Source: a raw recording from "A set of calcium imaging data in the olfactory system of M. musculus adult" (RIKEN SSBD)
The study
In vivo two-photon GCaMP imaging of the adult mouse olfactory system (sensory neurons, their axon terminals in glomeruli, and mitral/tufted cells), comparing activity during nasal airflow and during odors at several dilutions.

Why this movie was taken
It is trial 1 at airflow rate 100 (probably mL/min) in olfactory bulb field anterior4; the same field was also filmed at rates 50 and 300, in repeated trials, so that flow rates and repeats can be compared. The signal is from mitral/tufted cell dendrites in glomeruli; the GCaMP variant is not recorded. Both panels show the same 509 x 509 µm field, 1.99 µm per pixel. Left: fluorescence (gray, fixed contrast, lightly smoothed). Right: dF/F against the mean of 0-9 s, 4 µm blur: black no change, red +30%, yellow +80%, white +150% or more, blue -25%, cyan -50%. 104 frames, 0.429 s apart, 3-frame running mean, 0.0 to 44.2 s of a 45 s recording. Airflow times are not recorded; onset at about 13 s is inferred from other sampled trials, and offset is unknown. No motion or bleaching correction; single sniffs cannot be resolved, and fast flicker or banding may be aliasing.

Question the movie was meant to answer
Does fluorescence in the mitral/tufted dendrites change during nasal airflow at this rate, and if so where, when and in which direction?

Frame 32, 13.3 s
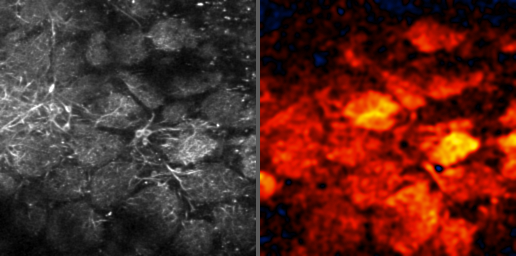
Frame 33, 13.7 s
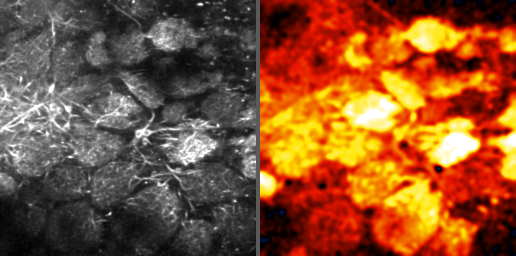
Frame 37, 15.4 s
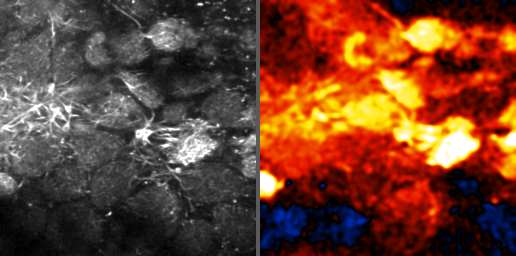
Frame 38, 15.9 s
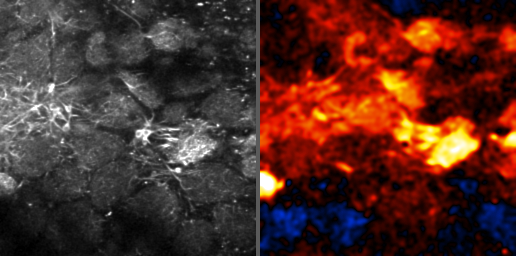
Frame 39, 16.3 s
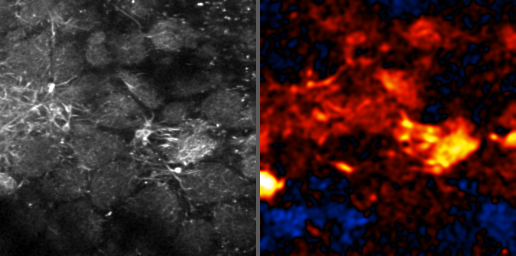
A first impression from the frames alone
One juxtaglomerular cell stays silent through the airflow surge, then fires alone about 6 s later. Seen: a compact dark hole sits in the cluster from 13.3 to 15.9 s while the tufts around it exceed +100%. The hole is at the same place, within about a cell width, as the lower cell that brightens from 18.9 s, peaks near 20-21.5 s and is still visible at 23.6 s. The same spot also lit at 2.6 s and again weakly at 41.6 and 44.2 s. The notes describe the late firing but not that this cell is the hole in the surge. Inference: it may be inhibited during the surge and released afterwards, or it may belong to a different, later-driven glomerulus. A bright resting level would shrink its dF/F and could make an unresponsive cell look like a hole, so true suppression is not shown.

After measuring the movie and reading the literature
Pulsing cell skips the airflow surge, fires after
In a mouse's smell-processing brain area, one small cell that pulses on its own fails to join the burst of activity set off by air through the nose in all six trials watched, and tends to become active again as its neighbours calm down.

Nasal airflow brightens most dendritic tufts in this field within a second. One small cell body beneath the central tuft does not join in. The first reader's hole and late bright spot are the same object, within 2 px, on a ring-like soma visible in the gray panel.

This non-response is the firm result: 6 of 6 trials. Median soma change is -13% to +8%, while two adjacent somata rise 95-187%. High resting brightness deepens the hole in dF/F, but the absolute signal is flat. The display's 3-frame mean blurs times by about 0.4 s and spatial smoothing leaks neighbouring light into the soma. Leaked light would hide a drop, not make one; averaging cannot create a rise lasting several seconds. Late frames clip, so the peak is underestimated.

The cell is spontaneously active, with irregular pulses before and after airflow. In the main movie it starts to recover at about 17 s, as the tuft decays, and peaks at 21 s. The late rise is clear in two of four repeats at rates 50 and 100 and not significant by mean in two; pooled replicates exceed all of 20,000 null draws. Recovery lies -0.9 to +1.7 s from tuft decay in 6 of 6 trials. At rate 300 the tuft lasts to 24.5 s and the cell rises at 24 s, not near its earlier 20-22 s peak. This is one trial, and a small image shift starts near 24 s.

Active suppression is less secure. Raw signal drops below its pre-onset range in 2 of 6 trials (50_2 and 300_3), and in none of four at rate 100. In 300_3 the drop is modest and begins about 2 s after onset. Inhibition followed by release is the best explanation at about 55%, but inhibition and cell type are untested. A cell simply not driven by airflow is the main rival.

Inhibited, continuously active juxtaglomerular neurons with variable rebound, and OFF cells tracking stimulus duration, were shown with odors in mice (PMC3578271). Clean-air suppression of superficial tufted cells is also known (PMC6597857). What remains is one cell followed across repeats and flow rates. The source paper was not found and the record has no text, so whether it reports this is unknown. The useful next check is the two unopened rate 300 trials, with airflow times and raw files.

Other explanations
1. Cell simply not driven by airflow, its irregular pulses falling late by chance: about 20%. For: no raw drop in 4 of 6 trials; 100_2 and 100_4 not significant by mean. Against: pooled replicates exceed 20,000 null draws; raw drop in 50_2 and 300_3.

2. Delayed ON response, for example from another glomerulus: about 12%. For: thin process runs downward from the soma. Against: in 300_3 the cell is low when it peaks at rate 100 (one trial).

3. dF/F ratio artefact as the whole explanation: under 5%. High resting level deepens the hole, but absolute signal is flat.

4. Motion or focus: about 5%. Drift 0.2 px or less in the main movie. In 300_3 a 0.5-1 px shift starts near 24 s, exactly when the cell brightens, so that rise may be partly movement; the low before it has 0.1 px.

5. Breathing aliased by the frame rate: about 3%; soma-tuft correlations in quiet time -0.46 to 0.38, not a full exclusion.

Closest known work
Nearest: PMC3578271 (opened), in vivo two-photon imaging of mouse juxtaglomerular neurons. 12% of responding cells INHIBITED, 3% OFF; OFF latency follows stimulus duration (Fig. 4A); inhibited cells tested were continuously active, 4 of 7 rebounded, with variable size (Fig. 4C). Same: ongoing activity, suppression, variable rebound, duration tracking. Differs: odor, synthetic dye, spikes recorded. Left as new: one cell followed over six nasal-airflow trials at three rates.

PMC6597857 (opened): superficial tufted cells suppressed by inhaling clean air (21 of 231; Fig. 4B), phasic per inhalation; no multi-second rebound in the passages read.
PMC6620393 (opened): rat slices, vasopressin tufted cells inhibited by nerve stimulation; rebound spiking in 9 of 23 after hyperpolarizing current.
PMC4219419 (opened): no OFF responses in almost 1000 external tufted cell-odor pairs, rare in glomerular interneurons; a caution on cell type.
PMC3027679 (opened): rat, tests deodorized air flow rate on mitral/tufted spontaneous activity; passages only.

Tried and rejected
ROI centring by temporal variance moved to the cell edge in shifted movies; its soma levels are not used. There the main-movie soma crossed threshold at 14.6 s and two others at 13.7 s, which I attribute to bright neighbours entering the ROI (inference); a check repeats the test on the soma ROI.
PCA unmixing gave negative surge values in five of six movies but +0.7 sd in 100_3, and tracked slow drift in three; not relied on.
A regular 4.6 s period in the main movie did not hold (2.8-11.6 s).
The second spot does not repeat the hole-then-late order cleanly (already active in 100_2; plane differs in 100_3, 100_4, 300_3), so no group claim is made.
"Raw suppression in every trial" was tested over 36 ROIs and failed in 4 of 6.

